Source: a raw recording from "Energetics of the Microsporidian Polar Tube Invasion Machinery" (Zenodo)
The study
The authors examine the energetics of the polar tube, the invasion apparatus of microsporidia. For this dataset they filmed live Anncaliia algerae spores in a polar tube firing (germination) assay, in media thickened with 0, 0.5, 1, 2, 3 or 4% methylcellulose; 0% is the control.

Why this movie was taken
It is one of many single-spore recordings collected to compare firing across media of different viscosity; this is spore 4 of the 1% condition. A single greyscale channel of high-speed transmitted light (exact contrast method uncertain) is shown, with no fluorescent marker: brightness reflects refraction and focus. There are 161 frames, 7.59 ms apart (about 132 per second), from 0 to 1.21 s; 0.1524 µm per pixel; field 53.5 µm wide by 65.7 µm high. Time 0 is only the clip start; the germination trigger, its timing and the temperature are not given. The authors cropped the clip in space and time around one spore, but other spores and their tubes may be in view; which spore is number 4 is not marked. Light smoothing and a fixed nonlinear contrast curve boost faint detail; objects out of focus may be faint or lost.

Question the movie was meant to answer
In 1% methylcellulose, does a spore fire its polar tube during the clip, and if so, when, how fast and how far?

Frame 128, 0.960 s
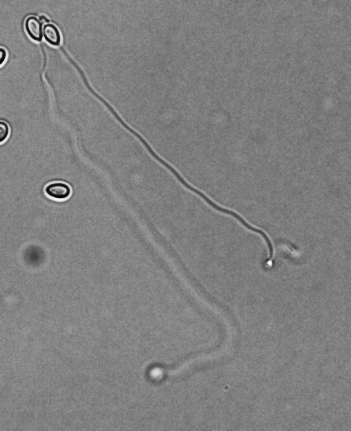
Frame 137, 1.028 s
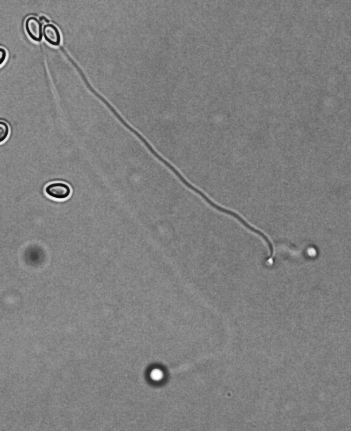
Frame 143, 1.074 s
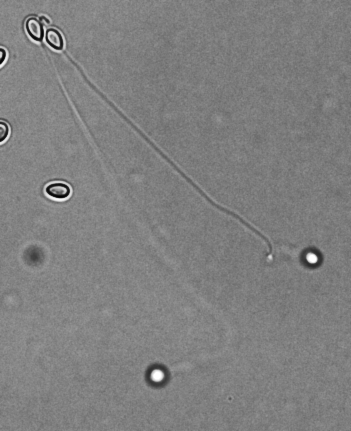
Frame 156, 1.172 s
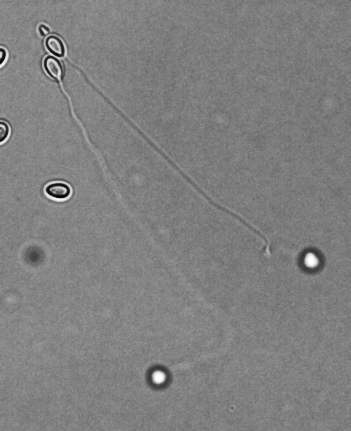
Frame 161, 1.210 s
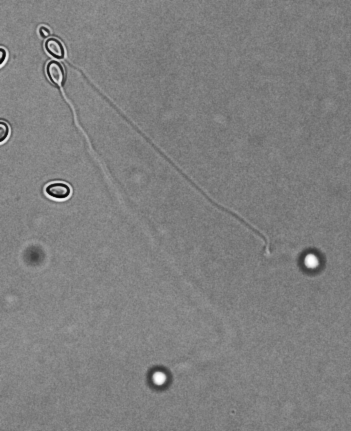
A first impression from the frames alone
An emptied polar tube hauls its own spore forward, with a jump inside one frame. Frames show: the left spore stays almost still until about 1.089 s, then moves about 3.6 µm within one 7.6 ms exposure (more than 450 µm/s). It slides past its partner and slows, moving roughly 7 µm in all. The isolated spore stays put, so sample drift cannot explain it. Inference: after discharge the tube wall stores elastic energy, and the spore was held (by its partner or the glass) until the bond failed. The background treats the tube as an extending conduit and does not mention a contractile phase afterwards. Recoil energy would belong in an energy budget of firing.

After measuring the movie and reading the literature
Emptied polar tube pulls its spore forward
In four of five fired microsporidian spores, the empty spore case moved along its own tube after delivering its contents, and in one of the five it did so with a sudden jump, probably because it had been stuck.

A microsporidian spore fires a long tube, passes its cell contents (the sporoplasm) through it and leaves an empty case. Force, tube stiffness, depth and the bond that held the spore were not measured, so the cause remains inference.

The movement is real. In the main clip the left case of a touching pair is nearly still at frames 140-145, is about 3.6-4 µm further on at frame 147, and has gone about 7.8 µm by frame 161, slowing. Frame 146 shows it in two places by eye, although automatic matching did not confirm the second image. A nearby unfired spore is still. The sample did slide 1.8 µm, but earlier, at about frames 85-122.

Across four discharging clips, 5 of 5 tubes straightened at cargo exit, 4 of 5 spores then moved along their tubes, and 1 of 5 jumped. A solitary spore in 1% moved about 3.1 µm smoothly, a spore in 0% about 0.9 µm, and one in 1% not at all. Two clips without visible discharge showed no straightening by eye. In the main clip the left tube was straight about 0.1 s before its spore moved, and the partner slid first. That suggests a held spore released suddenly, perhaps by its partner's slide; it is a single event.

Some results count against a simple stretched-string picture. The left tube is wavy again from frame 147 while the spore still moves about 4 µm. Both sporoplasms shift slightly away from their spores, by about 0.4-0.5 µm. Projected length falls 13% and 9% in the pair, but only these two tubes were traced, with hand-set ends, a defocused left tube and visible trace errors. Tilt in depth could produce part of that. It could not produce the spore's displacement, which is seen directly. Frame blending is unlikely because background noise in frame 146 is normal, though noise correlation between frames is above the clip median around the event.

Post-discharge shortening is known: Jaroenlak 2020 reports 24% in E. hellem and 3% in A. algerae, V. necatrix work infers a wall that stretches for cargo and contracts after, and a review repeats it. Keyword searches found nothing on it in the source paper. What remains is the hauling of the case and one sudden release; Frixione 1992, which I could not read, may already describe hauling.

Verdict: the observation is confirmed, tube shortening is the best cause, and wall elasticity, adhesion failure and relevance to the energy budget of firing are untested.

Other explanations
1) Stage drift or bulk flow: excluded for the jump (reference still); in 1% spore 1 there is drift along x, but the fired spore's motion is mainly along y (about -19 px) where references move <0.3 px. 3%. 2) Frame splice or blend: frame 146's background noise is normal (4.83) whereas a blend should lower it; but neighbour noise correlation is 0.13-0.17 near the event against a clip median of 0.06, and the spore region fits 0.61 x frame 145 + 0.16 x frame 147 with R2 0.75, which fits a spore moving during the exposure. 4%. Positions stay displaced afterwards, so a blend cannot make the jump itself. 3) Straightening or tilt in depth without true shortening: not excluded for the percentages, since length is 2D; 15% as whole cause. 4) Partner spore pushes or levers the left spore: 10% as main cause, about 40% as trigger; a solitary spore also moves. 5) Jet from the spore: cargo had already left at frame 128. 2%. 6) A retained membrane bridge or sporoplasm surface tension draws the tube in, instead of wall elasticity: not separable, 25%.

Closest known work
Nearest: PMC7526891 (Jaroenlak 2020, passages opened), same species: tubes shorten after cargo expulsion, E. hellem 24%, E. intestinalis 5%, A. algerae 3% at 3 s, along the tube rather than by retraction into the spore; cites Frixione 1992 for A. algerae (not accessible). Same: post-discharge shortening. Left as new: the spore case being hauled, and one sudden release; not in the passages read. My 9-13% is 2 tubes in one clip, in projection, and does not overturn their 3%. PMC10931468 (passages opened): V. necatrix tube shortens after cargo emergence; wall inferred to stretch and contract; 'mechanical recoil'; spores without ejection do not shorten. PMC10468886 (passages opened): review, rapid shortening once sporoplasm is released. PMC10381864 and PMC7040029 (passages opened): PTP1 elasticity only. PMC10865828: abstract opening only.

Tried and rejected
Fixed-template tracking of the left spore failed across the jump (rotation and overlap, a check, L column); replaced by later-frame and rotated templates. Automatic ghost matching in frame 146 did not discriminate from the control frame (0.38 in both), so the double image rests on visual inspection. The first tube trace followed a wrong path at frames 135-145 and was discarded. Dropped from my first version: the claim that the sporoplasm anchors the tube firmly, and that about 10% shortening revises the printed 3%. No force is given: local viscosity and distance from the glass are unknown.

